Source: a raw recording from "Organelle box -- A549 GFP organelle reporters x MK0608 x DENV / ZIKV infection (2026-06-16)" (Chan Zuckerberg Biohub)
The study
Live human A549 lung adenocarcinoma cells, each well with one GFP organelle marker and one mCherry virus reporter, are filmed with or without dengue (DENV) or Zika virus, and with MK-0608, a chemical inhibitor of viral genome replication, or its solvent DMSO.

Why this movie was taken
It is one of 16 fields of well D1 (DENV plus 30 uM MK-0608); other wells with this marker are DENV with DMSO, and uninfected with either. Fields may overlap and are not independent replicates. Top left: GFP-SEC61B (endoplasmic reticulum). Top right: label-free phase, one plane. Bottom left: mCherry pAL40, a DENV infection sensor; from general knowledge, such sensors are anchored in the endoplasmic reticulum and are designed to enter the nucleus when cut by the viral protease. Bottom right: merge, GFP green, mCherry magenta. Four frames, at 0, 6, 12 and 18 h after the first; filming began a few hours after virus was added, dose not given. 0.353 µm per pixel. Spinning-disk confocal; GFP is a maximum projection that may not span the cell depth. Gamma 0.7, fixed contrast; bright parts can saturate. No bleaching, drift or focus correction. Cells can move, divide or detach unseen between frames.

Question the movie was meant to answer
With virus and MK-0608 both present, where is the sensor signal over time, and do the endoplasmic reticulum and the cells change?

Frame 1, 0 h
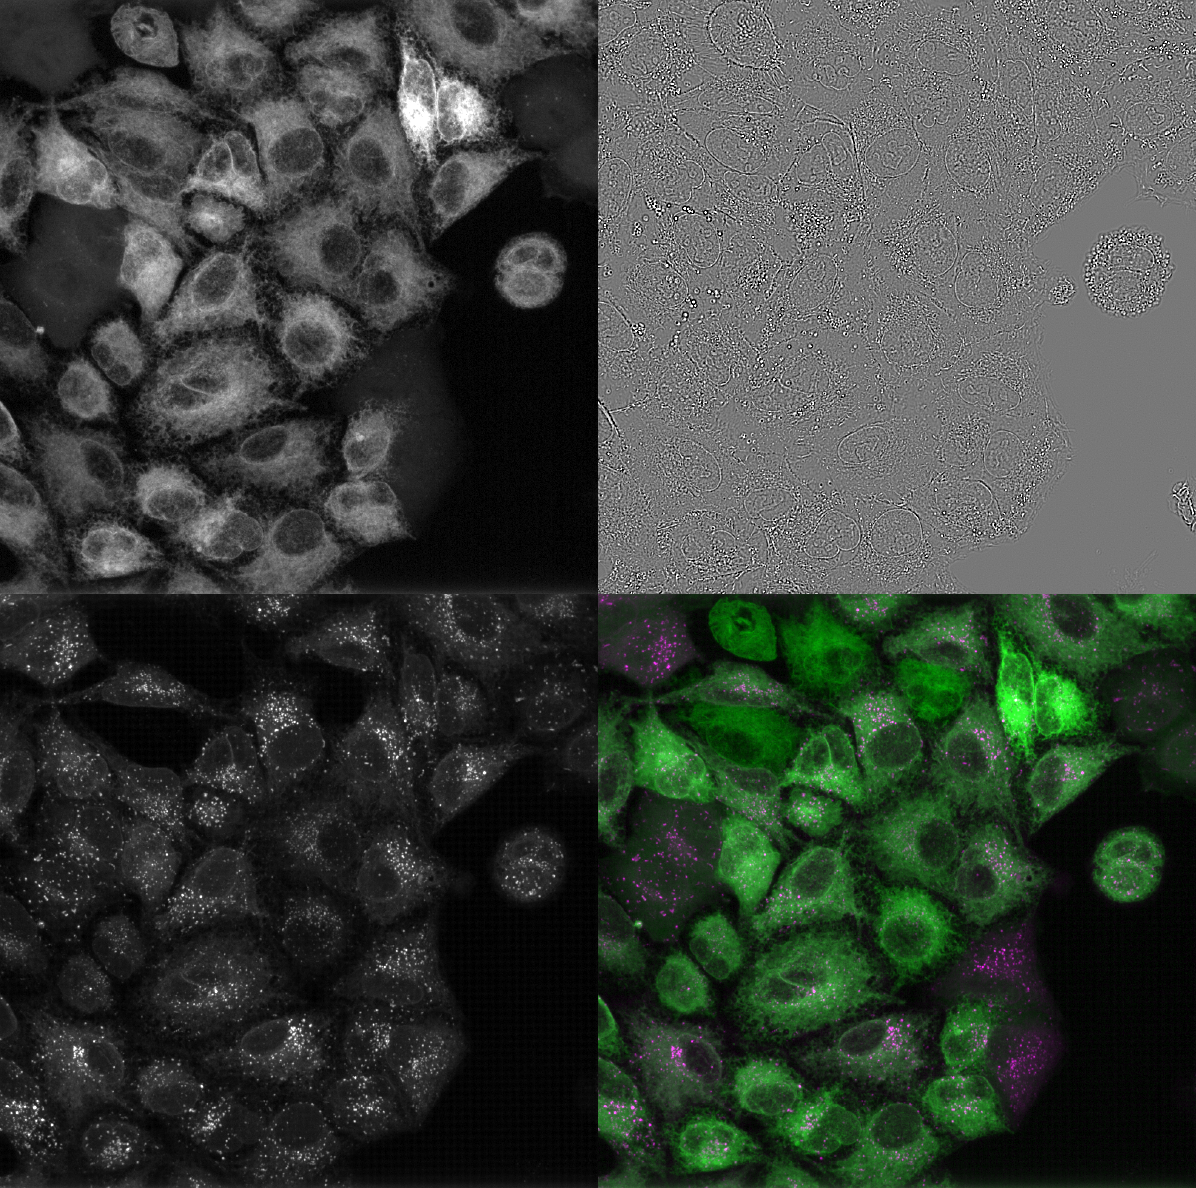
These A549 epithelial cells carry two reporters on one membrane system. GFP-SEC61B, a subunit of the translocon that threads new proteins into the endoplasmic reticulum (ER), marks a network continuous with the nuclear envelope. Dengue uses this membrane too: its genome is translated there into one polyprotein, which viral NS2B-NS3 and host proteases cut, and replication complexes form in remodelled ER. The sensor is designed to be cut by that viral protease and send mCherry into the nucleus. MK-0608 should block genome copying, leaving only incoming genomes to supply protease, so the test is whether the sensor stays out of nuclei and the ER keeps its form.

At this point most cells look uncleaved: the sensor gives a faint cytoplasmic and nuclear-rim signal, with nuclei at about two thirds of the cytoplasmic level, as in uninfected wells. It also sits in bright, often juxtanuclear puncta that SEC61B does not match; these are probably lysosomes holding acid-resistant mCherry, and uninfected cells have them too. SEC61B shows lacy peripheral ER and sharp, sometimes folded nuclear envelopes. Expression is mosaic: about four neighbouring cells lack detectable sensor and cannot report, while others have little SEC61B. One sensor-negative cell is probably in mitosis, since its smooth ER has no rimmed nucleus and surrounds a cleared zone crossed by a bar. Most cells are spread in a sheet with a free edge; one beyond it is rounded, with two nuclear compartments, perhaps after division. Dark nuclei this early cannot separate drug block from early or absent infection.

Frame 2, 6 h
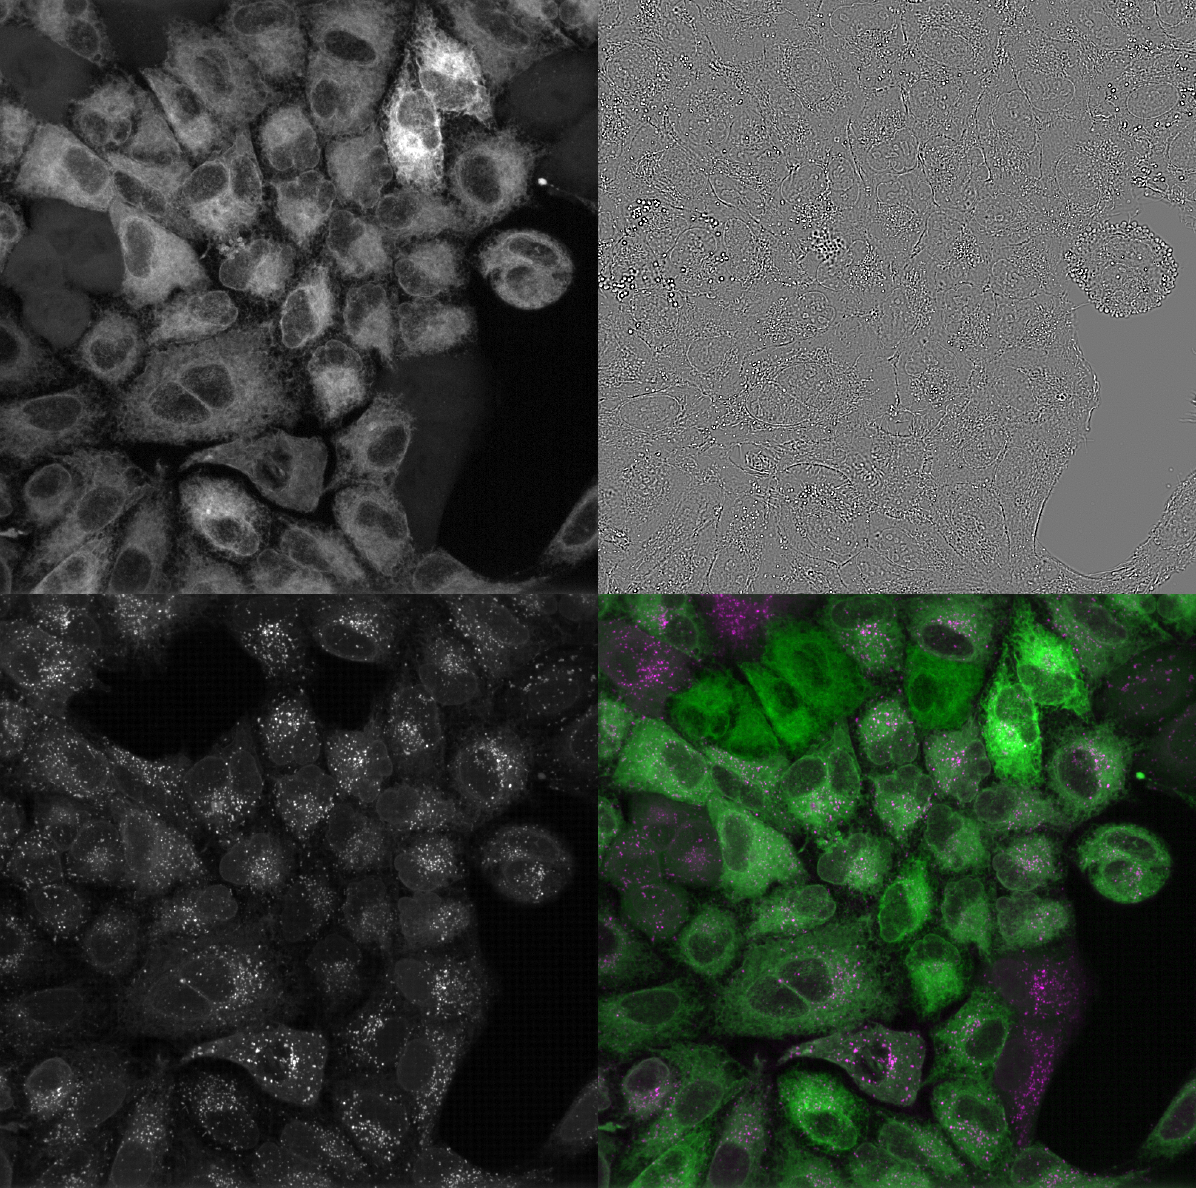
Through this interval the sensor stays out of nuclei: reporting cells still have nuclei darker than, or about equal to, the faint ER-like signal around them, with bright puncta outside. None shows clear evidence of cleavage. Uninfected wells look the same, but in DENV with DMSO some cells already have filled nuclei by now, so the lack of response here fits a protease supply slowed by MK-0608, though by itself it is weak evidence.

The sheet has become more crowded. Many central cells are smaller, with lobed nuclei to one side and dense SEC61B and sensor puncta on the other. Cell division probably contributed, since newly re-formed nuclei can be lobed, and migration could also bring cells in. One angular cell is probably dividing now: its smooth, dim SEC61B surrounds a small cleared zone crossed by a bar, with no rimmed nucleus. In mitotic human cells the spindle occupies such a membrane-free zone, with ER packed around it [PMC9066052]. Its uncut sensor also avoids the cleared zone, and coarse puncta lie around it. The peripheral ER elsewhere remains lacy, without a common collapse.

The large cell's apparent envelope fold now looks like the border between two nuclei. The isolated round cell has widened and keeps two compartments, so it may be binucleate rather than freshly divided.

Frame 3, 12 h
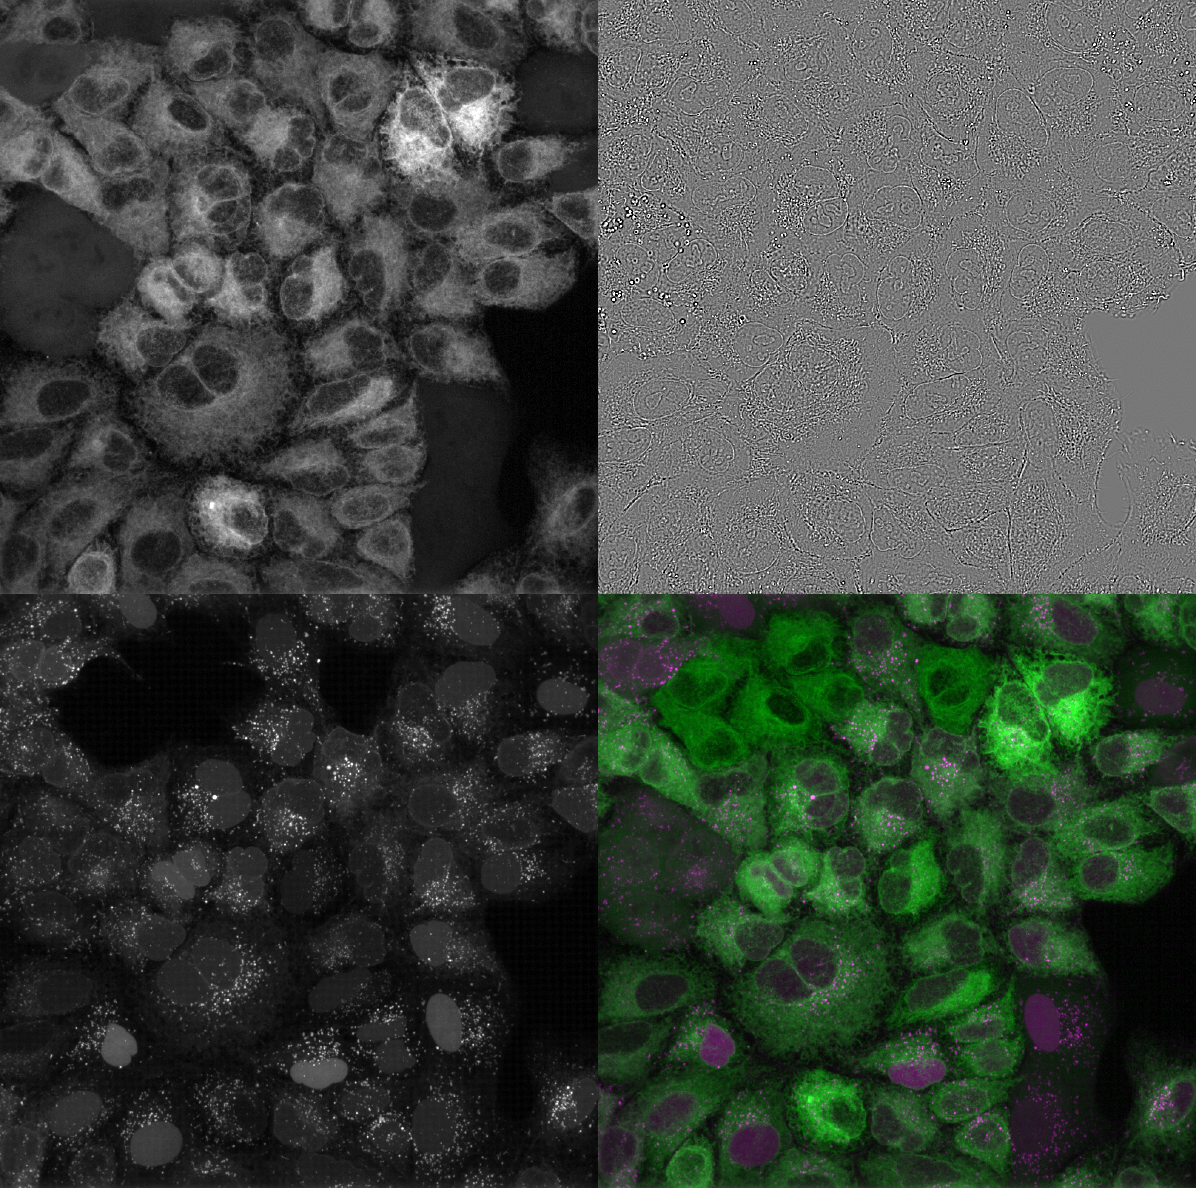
The sensor has now begun to enter nuclei, so some dengue protease is probably active despite MK-0608. At 6 h reporting nuclei were dark or matched their surroundings; now the typical nucleus about equals its cytoplasm, many exceed it, and the sensor rim has often faded into an even nuclear fill. About six stand out, including one in a SEC61B-poor edge cell and two facing each other in rounded cells, while many others, such as both nuclei of the large binucleate cell, are only slightly raised. SEC61B stays excluded from nuclei, arguing against general envelope leakage.

Uninfected cells, with or without MK-0608, keep dark nuclei at this time, so virus-independent cleavage is an unlikely cause. In DENV with DMSO about half the nuclei already hold well over the cytoplasmic level, so the response here is later and weaker, as expected if the drug cuts protease supply. MK-0608 targets genome copying, not the protease, so translation of incoming genomes could supply enough enzyme over time; incomplete block is also possible.

The ER remains lacy, whereas in DENV with DMSO it is starting to gather into dense masses beside nuclei. The two rounded cells with closely facing nuclei are probably new daughters. The angular and isolated round cells can no longer be identified; their fates are unknown.

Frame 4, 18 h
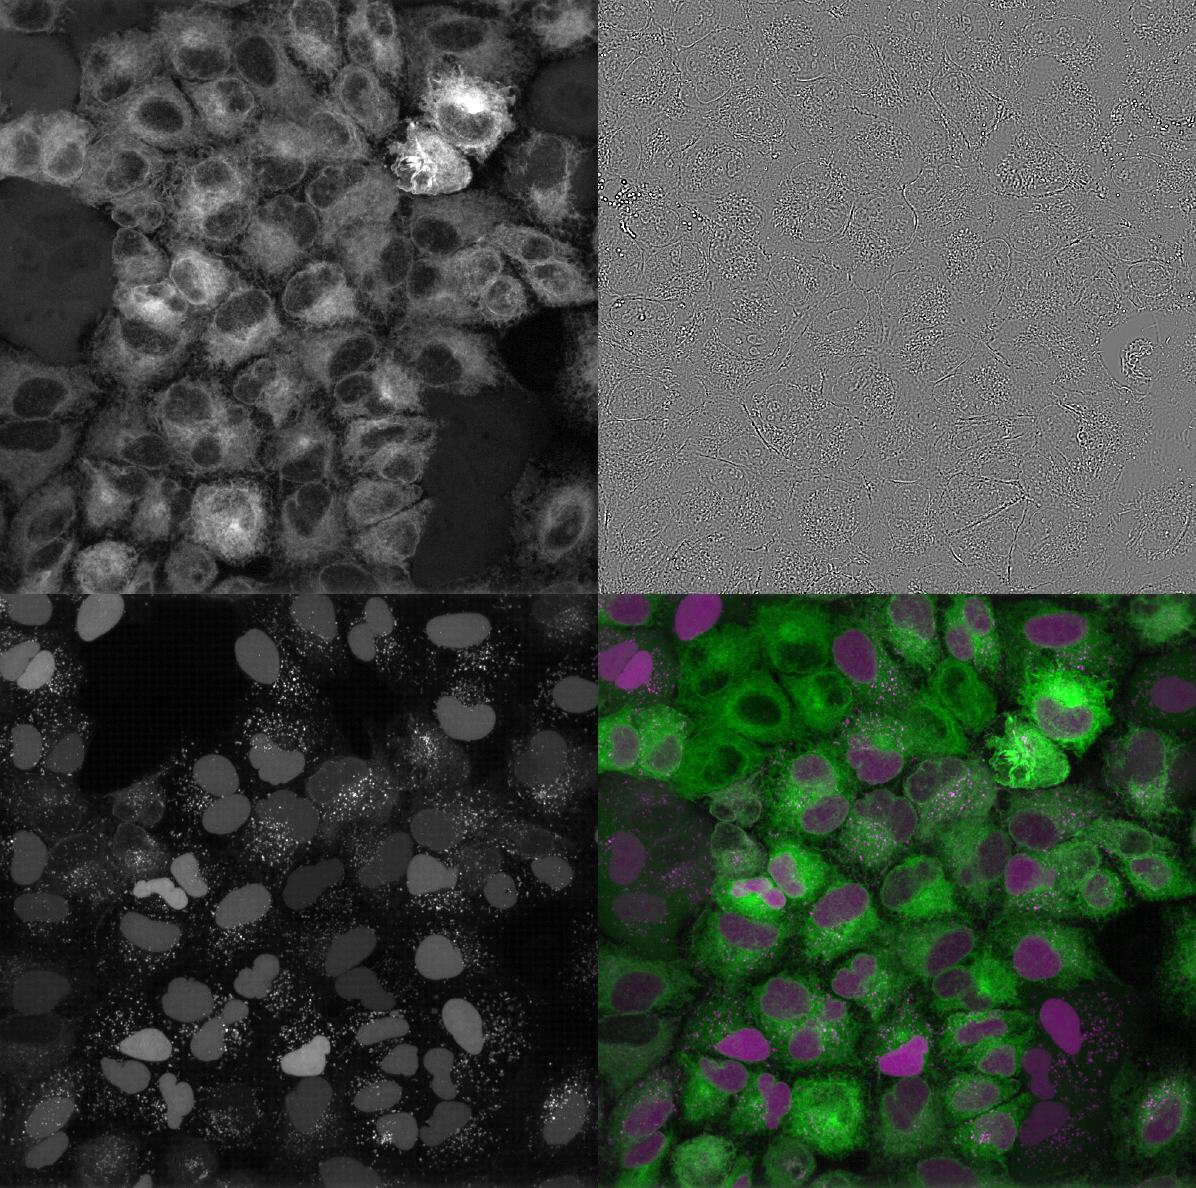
The sensor has now entered the nuclei of most reporting cells, commonly at about twice the cytoplasmic level or more, and its faint ER-like pool and rims have largely gone from responding cells. Response times differ, but accumulation has not levelled off: the nuclei brightest at 12 h that can be followed have gained about half as much again to nearly double, while others have caught up. The two likely daughters now have bright, lobed nuclei, whereas some central and right-hand cells remain weak or dark. Sensor-negative cells still have dark nuclei despite SEC61B, arguing against bleed-through.

Uninfected nuclei are still dark at this time, so the response needs virus. It resembles DENV with DMSO about 6 h earlier, so MK-0608 delayed the sensor rather than stopped it. Because a protease acts catalytically and cut sensor accumulates, small amounts from incoming genomes could suffice, but incomplete replication block fits too.

The ER remains reticular in most cells, with moderately dense SEC61B beside many nuclei, as in uninfected wells. It lacks the compact, very bright juxtanuclear ER masses that DENV with DMSO cells have by now; similar clusters house flavivirus replication in other work [PMC10754076], so the drug has probably limited replication. One of the two brightest SEC61B cells has compacted, its ER coarse and tangled, perhaps from stress or overexpression; it lacks clear nuclear sensor, so infection need not explain it.

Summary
Dengue genomes are translated at the ER, and the viral protease that results should cut the ER-anchored sensor and send mCherry into nuclei. MK-0608 should block genome copying, but not translation of genomes already delivered. At 0 and 6 h, A549 nuclei were darker than the surrounding sensor signal or about equal to it, with bright puncta outside that are probably lysosomal. By 12 h many nuclei were weakly raised and about six stood out. By 18 h most reporting cells had bright, still brightening nuclei and little ER-like sensor left, while some remained weak or dark. SEC61B stayed outside nuclei, so a leaky envelope does not explain the shift. Uninfected fields, with or without drug, kept dark nuclei to 18 h, so the rise reports infection. Dengue without drug gave the same change about 6 h sooner and stronger. The sheet meanwhile became more crowded with smaller cells, nearly filling the open space by division, probably caught at 0 and 6 h, and perhaps migration. Most cells kept a reticular ER. The system therefore behaves as if protease still builds up under MK-0608, but slowly.

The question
Largely answered. The sensor is outside nuclei at 0 and 6 h, entering them at 12 h, and mostly nuclear at 18 h. The typical nucleus-to-cytoplasm ratio went from about 0.65 at 0 and 6 h to 1.0 and then 1.9; it stayed near 0.6 to 0.8 in uninfected fields and reached about 2 at 12 h and nearly 6 at 18 h in DENV with DMSO. A similar dengue sensor in U2OS cells began to move about 8 h after infection and did not move in mock cells [PMC9640912]. MK-0608 thus delayed and weakened the response without preventing it. Protease from incoming genomes and incomplete replication block both remain possible; reported half-inhibitory doses against flaviviruses are 5 to 15 µM [PMC4862633], so 30 µM need not be a complete block. The ER showed no common collapse or rearrangement, whereas in DENV with DMSO many cells packed ER into dense masses beside the nucleus by 18 h. The drug therefore probably spared the ER by limiting replication. The angular cell at 6 h was probably in mitosis; the tangled, compacted cell at 18 h is an unexplained exception. No widespread rounding or cell loss appeared, although six-hour gaps could hide deaths. The comparison rests on one or two fields from one well per condition, and a second field with virus and drug responded more patchily, so the size of the drug's effect is uncertain.

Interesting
1. Sensor-negative cells stay grouped and grow from about four cells at 0 h, one of them probably in mitosis, to about seven by 18 h, always with dark nuclei. This could be a clone that has silenced or lost the sensor. Moderately sure, because migration could contribute. Frequent imaging with lineage tracking, then genotyping, would test it.

2. Sensor puncta persist at 18 h, often looking finer or dimmer, while the ER-like pool disappears. The area of bright puncta fell by about a fifth here and in a DENV with DMSO field, but rose by half or more in two uninfected fields, so bleaching is an unlikely cause. The puncta may be a store the protease cannot reach, with less fresh sensor delivered as cleavage proceeds. Persistence is clear; dimming is less so, since a second field with virus and drug did not show it. A lysosome marker, bafilomycin and a cleavage-resistant sensor would test this.

3. Many nuclei are lobed, and some at 18 h look fragmented into several bright parts. Lobed nuclei also occur in uninfected wells and are prominent in DENV with DMSO, where dense ER often sits in the indentation. Recent division, mitotic errors, crowding, or pressure from ER could each produce this. The shapes are clear and the cause is unknown. A DNA marker filmed every few minutes, with lobed nuclei counted across all four conditions, would separate viral, drug and cell-line effects.

